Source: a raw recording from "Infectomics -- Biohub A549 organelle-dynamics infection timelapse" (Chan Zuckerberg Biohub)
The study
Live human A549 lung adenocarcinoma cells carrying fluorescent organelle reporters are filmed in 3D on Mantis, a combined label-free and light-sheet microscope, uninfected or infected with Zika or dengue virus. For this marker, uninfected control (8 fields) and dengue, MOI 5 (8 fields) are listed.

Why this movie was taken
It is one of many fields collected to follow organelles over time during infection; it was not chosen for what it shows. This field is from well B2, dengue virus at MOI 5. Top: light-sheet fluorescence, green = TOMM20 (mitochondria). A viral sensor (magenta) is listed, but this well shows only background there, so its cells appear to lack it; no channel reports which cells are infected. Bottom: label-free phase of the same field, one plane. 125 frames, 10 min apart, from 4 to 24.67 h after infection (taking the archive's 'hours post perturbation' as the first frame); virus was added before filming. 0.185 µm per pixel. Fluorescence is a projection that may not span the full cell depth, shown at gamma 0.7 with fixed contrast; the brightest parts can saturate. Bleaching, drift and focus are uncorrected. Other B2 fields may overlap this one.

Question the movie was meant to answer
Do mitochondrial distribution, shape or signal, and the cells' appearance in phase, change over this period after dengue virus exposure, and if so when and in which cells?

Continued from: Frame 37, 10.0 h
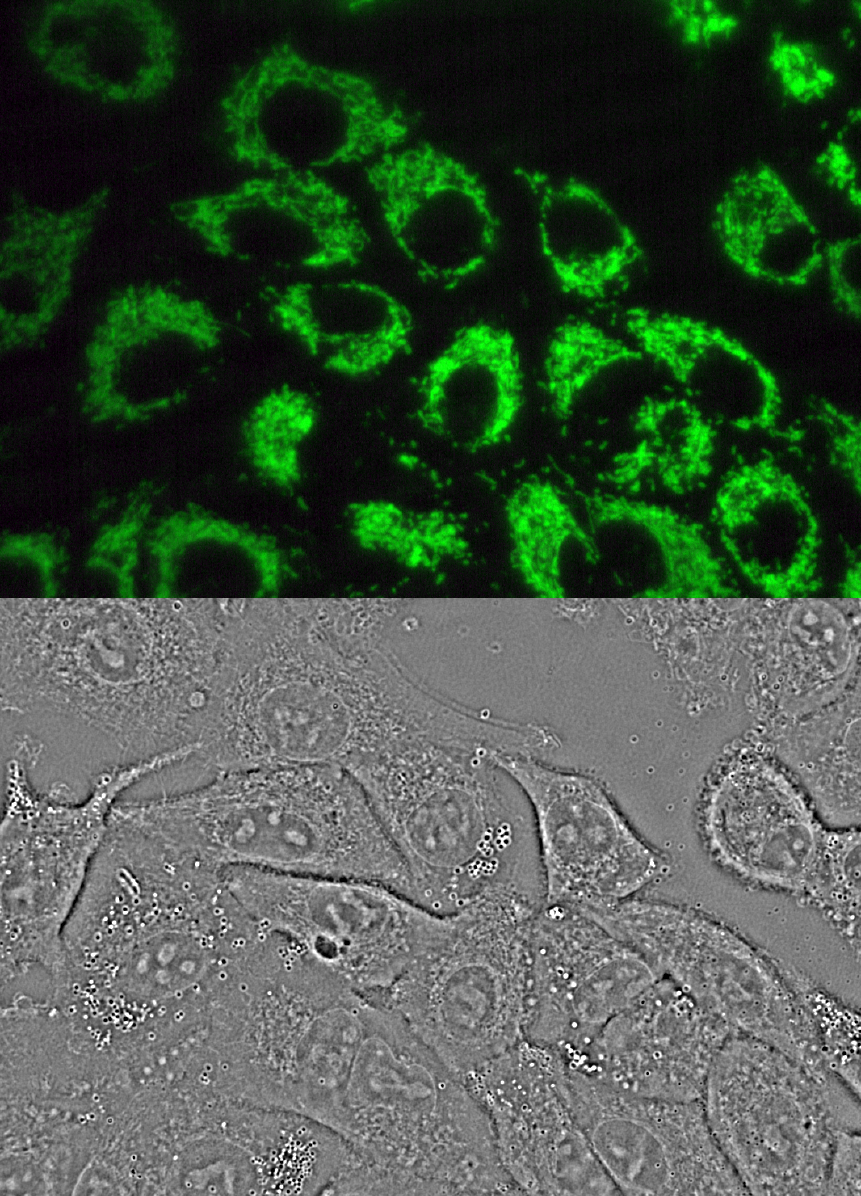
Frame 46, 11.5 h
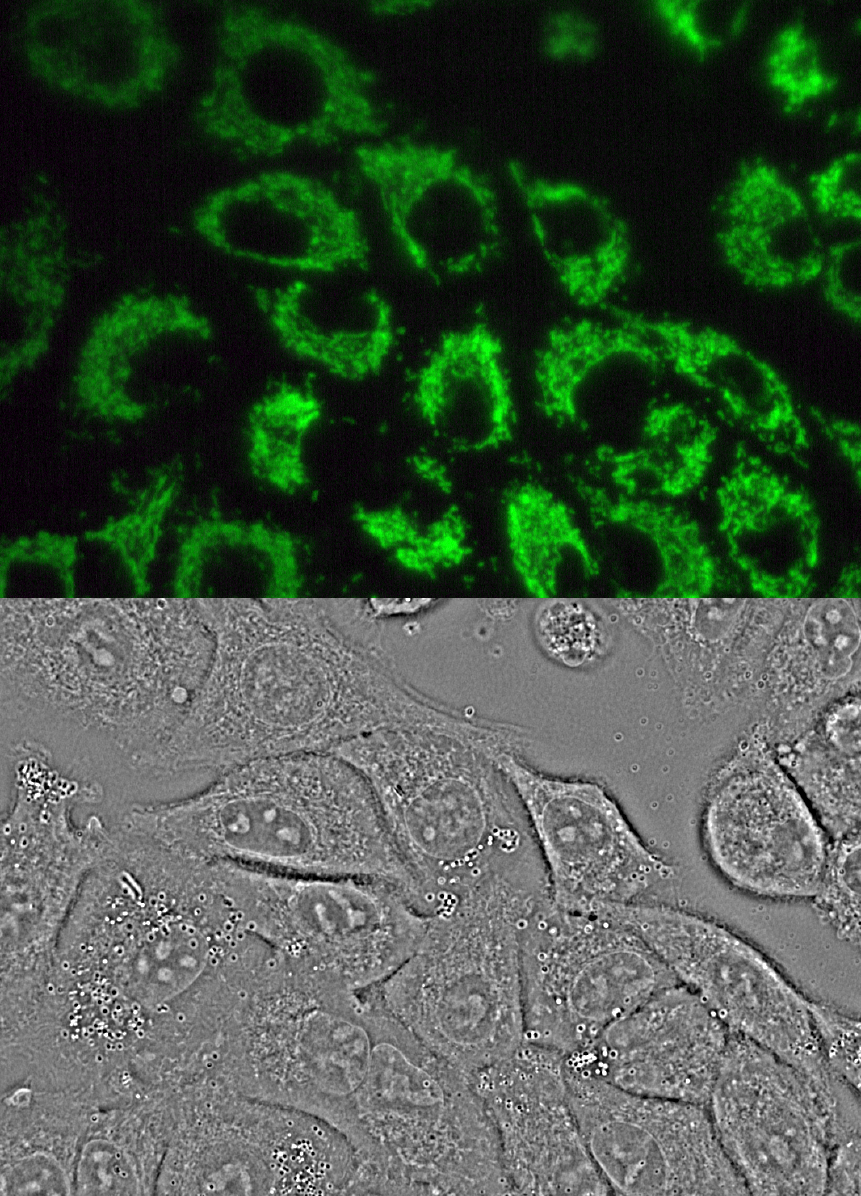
The rounded cell near the right margin stops blebbing again and starts to spread. Its surface beads are gone by 10.3 h, it stays a smooth dome until 10.7 h, then broadens by 11.5 h with an intact nucleus and its mitochondria still on one side. Repeated blebbing followed by spreading weakens apoptosis as an explanation at this stage.

In the cluster, one cell's compact clump spreads from about 11.0 h into an arch over its nucleus, while its upper-left neighbour's ring opens into a cup beneath the nucleus. The dark body on that neighbour is no longer evident by 11.0 h, without obvious harm to the cell. The left-margin cell withdraws its process by 10.3 h, so that protrusion was exploratory.

A round, granular body with weak TOMM20 signal appears in the gap between 11.0 and 11.2 h, probably a detached, perhaps dying cell drifting in, since no attached cell stood there before; dengue's role is unknown. Short rods persist at several network edges, but perinuclear networks remain, with no shared collapse or elongation.

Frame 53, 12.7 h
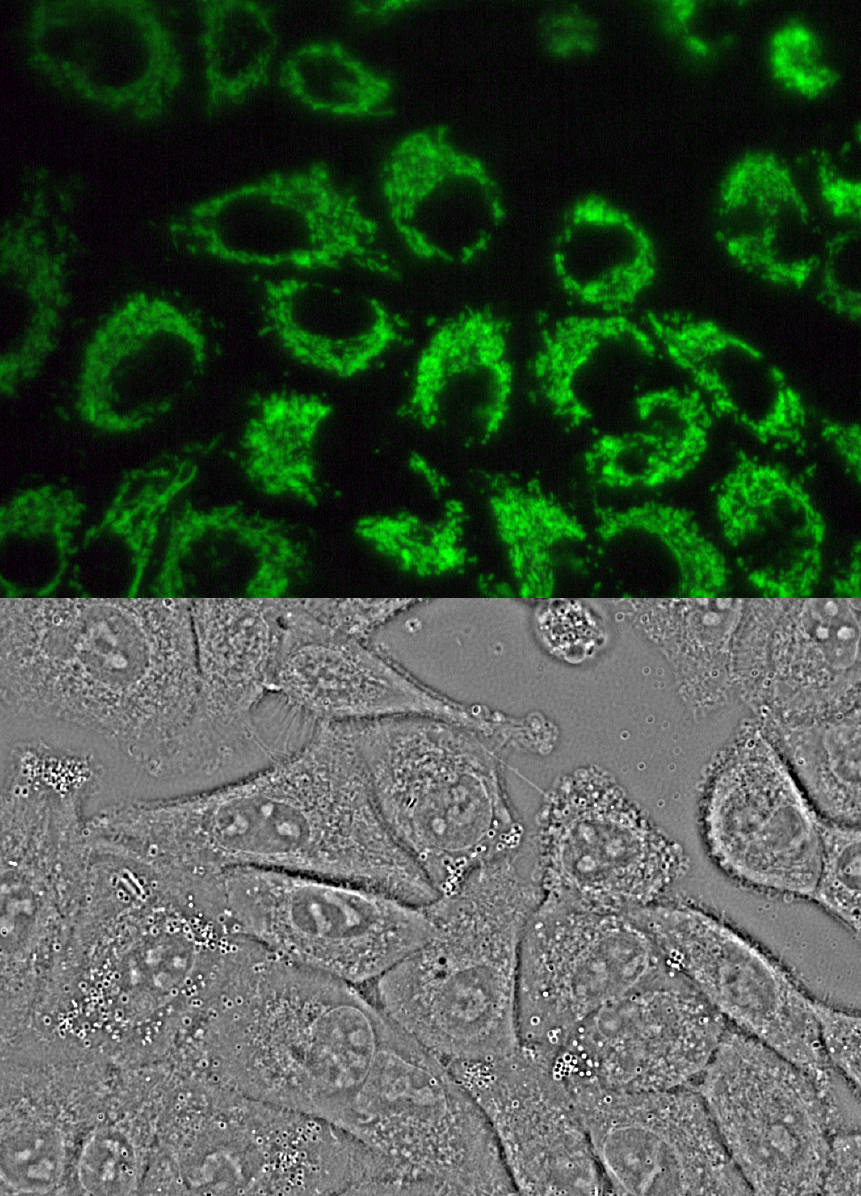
A large, spread cell at the top of the cluster divides. It is flat at 11.7 h, pulls in its edges by 11.8 h and stands tall at 12.0 h. Two daughters, joined at a narrow point that is probably the intercellular bridge, are present by 12.3 h. Each inherits mitochondria, which form a ring around its nucleus by 12.7 h. The daughters flatten within about 20 minutes, and one sends out a long process, probably reusing adhesions along the mother's retraction fibres. This cell can still complete its cycle, but its infection status is unknown.

Below it, a sharp-edged cell loses its tapered upper-left extension and by 12.3 h is domed and covered in beads, probably blebs. Its mitochondria close from two separate masses into a ring around an intact nucleus, suggesting contraction rather than death. The repeatedly blebbing right-margin cell has beads again from 11.8 h, so its spreading was incomplete. Other networks persist, with no shared dengue-like change.

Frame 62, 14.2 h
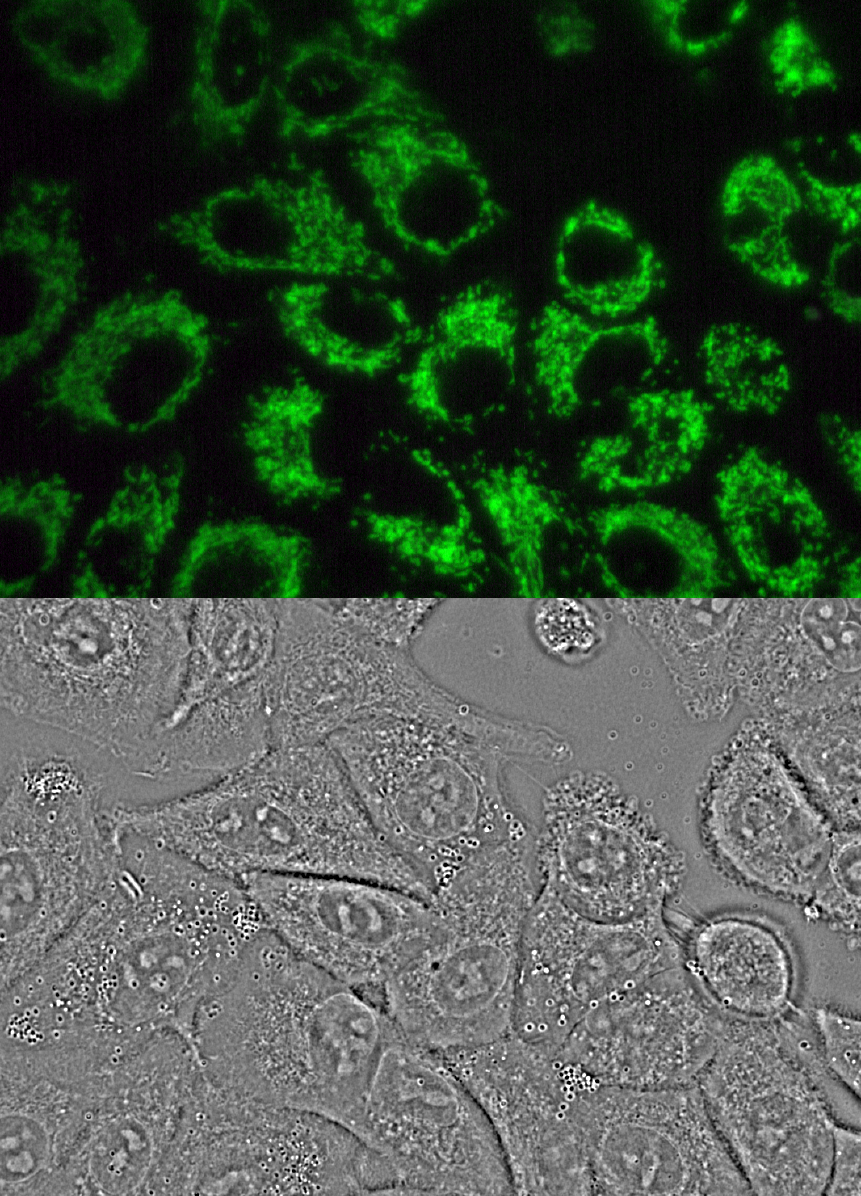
An elongated cell on the right side of the cluster has rounded up, very probably to enter mitosis. It is still stretched and sharp-edged at 14.0 h, then by 14.2 h stands as a smooth dome tethered to its surroundings by short retraction fibres. No nuclear outline or nucleoli can be made out, but an aligned chromosome plate is not clear either, so prometaphase is likely but unproven. Its mitochondria form an elongated network around the nucleus until about 13.3 h, bunch unevenly toward one end by 13.7–14.0 h, then become separate dots scattered through the cell. As in the 4.7 h cell, mitotic fission explains this without a viral cause.

The daughters from the 12.3 h division keep flattening, and the mitochondrial ring of the one with the long process loosens into a wider mesh. The beaded cell below them keeps its beads, intact nucleus and mitochondrial ring, so its blebbing is sustained without signs of death. Interphase neighbours keep their perinuclear networks, with no shared dengue-like change.

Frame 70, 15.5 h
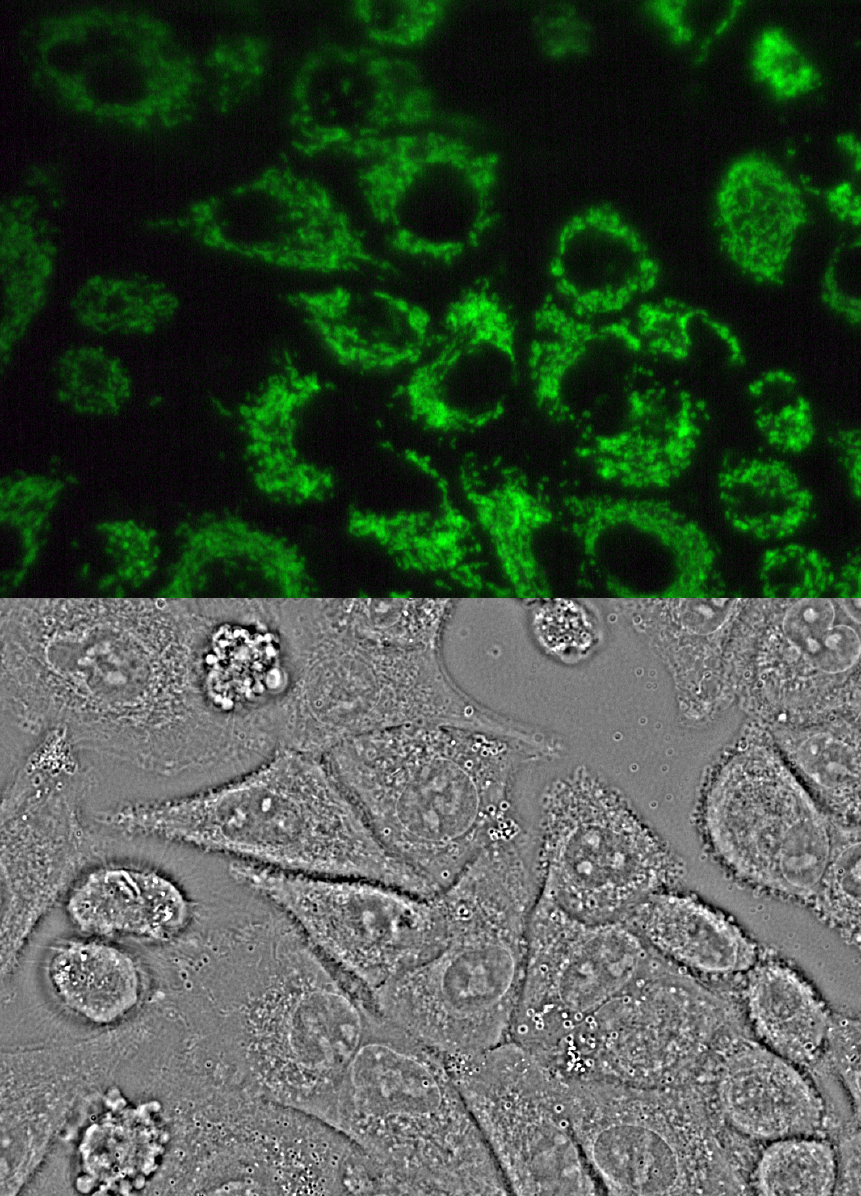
Three cells divide in this interval, while two others collapse in a way that suggests death. The dome seen at 14.2 h has already cleaved by 14.5 h, which supports the prometaphase reading. The cell below it rounds up, shows a probable chromosome band at 14.7 h and cleaves by 15.0 h. The granule-bearing cell on the left contracts at 15.0 h, is round at 15.3 h and has formed two daughters by 15.5 h. In the two right-hand divisions, mitochondria are scattered as separate pieces before cleavage, then regroup into one-sided clumps or partial rings in the daughters.

The first cell to die is one of the two daughters of the 12.3 h division. This narrow cell at the upper left is flat with a mitochondrial ring at 14.5 h, yet by 14.7 h it has shrunk into a densely blebbed body trailing retraction fibres; its ring collapses into a clump by 14.8 h and then dims. Its sister stays flat and keeps its network. A lower-left cell follows by 15.5 h. Unlike the right-margin blebber, neither shows a nuclear outline, so apoptosis is likely for the first and possible for the second. Dengue could contribute, but infection status is unknown, and the surviving interphase neighbours keep their networks.

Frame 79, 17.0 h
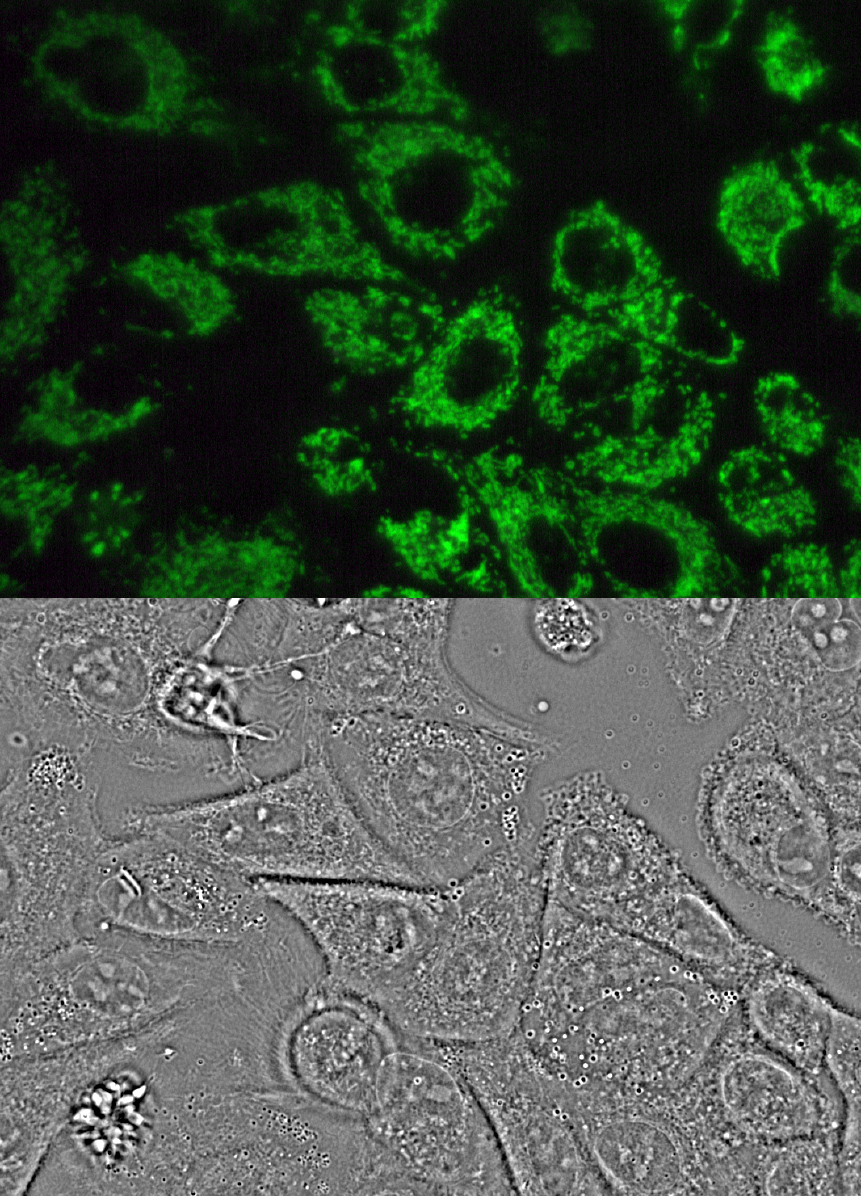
The first dying cell passes from blebbing to a later stage that strongly supports apoptosis. Its blebs give way to spikes by 16.0 h, then to long, branching, partly beaded threads around a shrunken body, and its weak TOMM20 signal is almost gone at 17.0 h. In other apoptotic cells, such threads help shed apoptotic bodies. The lower-left cell stays compact and blebbed with TOMM20 in scattered clumps, so death is now more likely there too. Dengue's role in either remains unknown.

A central cell meanwhile probably enters mitosis. Its mitochondrial crescent is stable until 16.5 h, closes into a broad mass as its edges retract at 16.7 h, and becomes a small, uneven cluster inside a rounded dome by 17.0 h; no chromosome plate is clear yet.

The two left daughters respread within about 30 minutes, regain nuclei and gather mitochondria to one side. Neighbours keep perinuclear networks, with no shared collapse.

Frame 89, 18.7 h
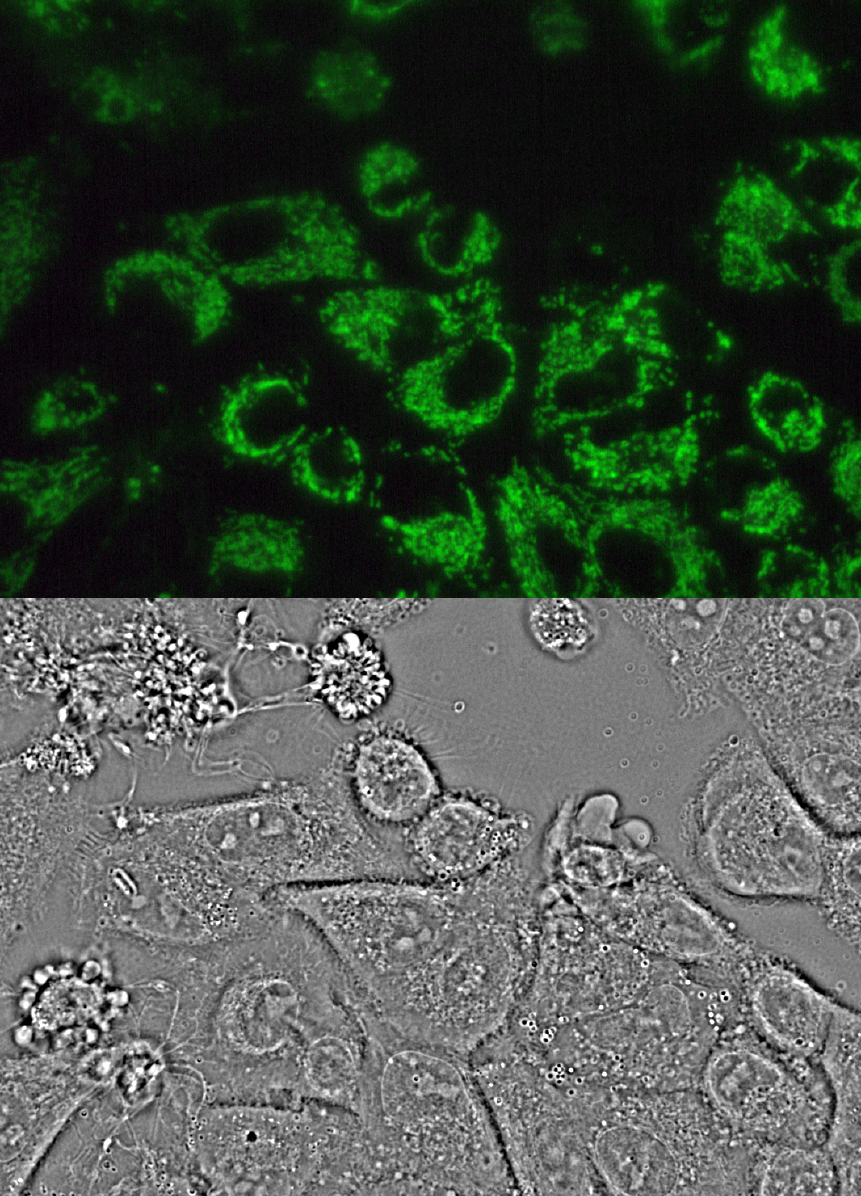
Cell death is now spreading among attached cells while others still divide. Two flat cells along the top collapse into blebbing bodies at 17.2 and 17.3 h, and their mitochondrial networks are replaced by dim, diffuse TOMM20 signal; the first is the remaining daughter of the 12.3 h division, so both sisters have now collapsed. The lower daughter of the 15.5 h division follows: flat with a mitochondrial ring at 18.3 h, a blebbed ball at 18.5 h. The ring-bearing cell at the cluster's upper edge, beaded for about six hours, puts out large blebs by 18.7 h and keeps only scattered TOMM20 dots. Its network was still a clear ring at 18.5 h, so no prolonged fragmentation precedes collapse, but long blebbing did. The earlier lower-left dying cell now trails long threads, strengthening apoptosis there. The clustering in time fits a delayed dengue effect or antiviral response; uninfected wells filmed the same way show little such blebbing, so light alone is an unlikely cause, though infection status is unknown.

The suspected mitosis is confirmed: the central dome yields two unequal daughters by 17.3 h, which flatten and gather mitochondria around visible nuclei. Above it, another cell rounds up by 17.8 h with scattered mitochondria, divides by 18.2 h, and its daughters form crescents by 18.7 h. A cell at the lower edge rounds at 17.5 h and respreads by 18.2 h, possibly a further division. Surviving interphase neighbours keep their networks.

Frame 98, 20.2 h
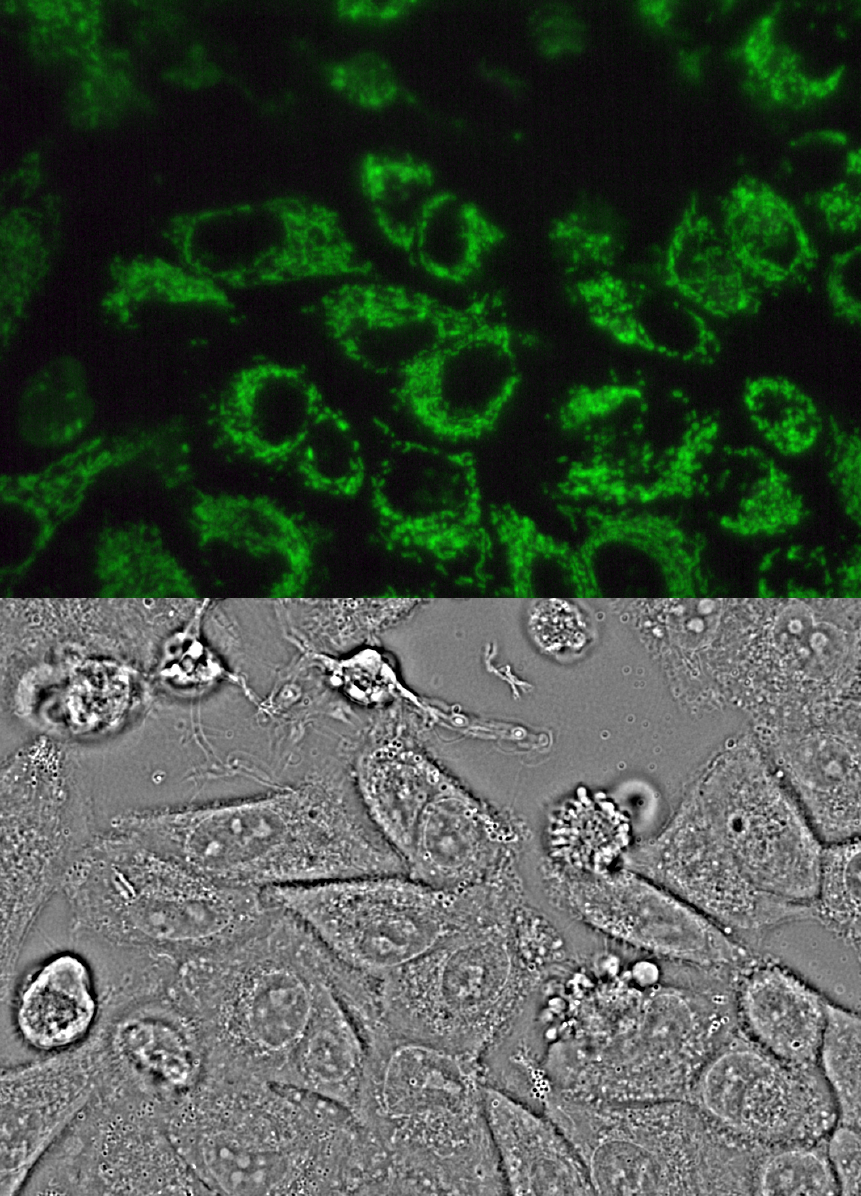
Death continues to claim individual attached cells, and the latest one starts abruptly. The ring-bearing cell with granules along its edges, on the right side of the cluster, keeps a mitochondrial network around its nucleus at 20.0 h. By 20.2 h it has contracted and sprouted blebs, and its network has become a compact clump with scattered pieces. A change this fast suggests apoptotic actomyosin contraction and again argues against prolonged fragmentation beforehand.

The cell at the cluster's upper edge replaces its few large blebs with a dense coat by 19.2–19.3 h and keeps only a small, dim TOMM20 cluster, which makes apoptosis likely. One dying cell at the top extends beaded threads, while the left-hand daughter that collapsed at 18.5 h loses its blebs and becomes a smooth body with diffuse TOMM20 by 20.0 h, perhaps through secondary necrosis.

The long-blebbing right-margin cell does the opposite for now: its beads are gone and by 19.0 h it has flattened into a sharp-edged polygon. A second, looser mitochondrial network emerges beside its dense one, so two overlapping cells probably share that area. The daughters of the 18.2 h division flatten by 19.0 h, and their crescents extend around their nuclei. Most surviving neighbours keep tubular networks, so any dengue effect appears as scattered death, still of unproven cause.

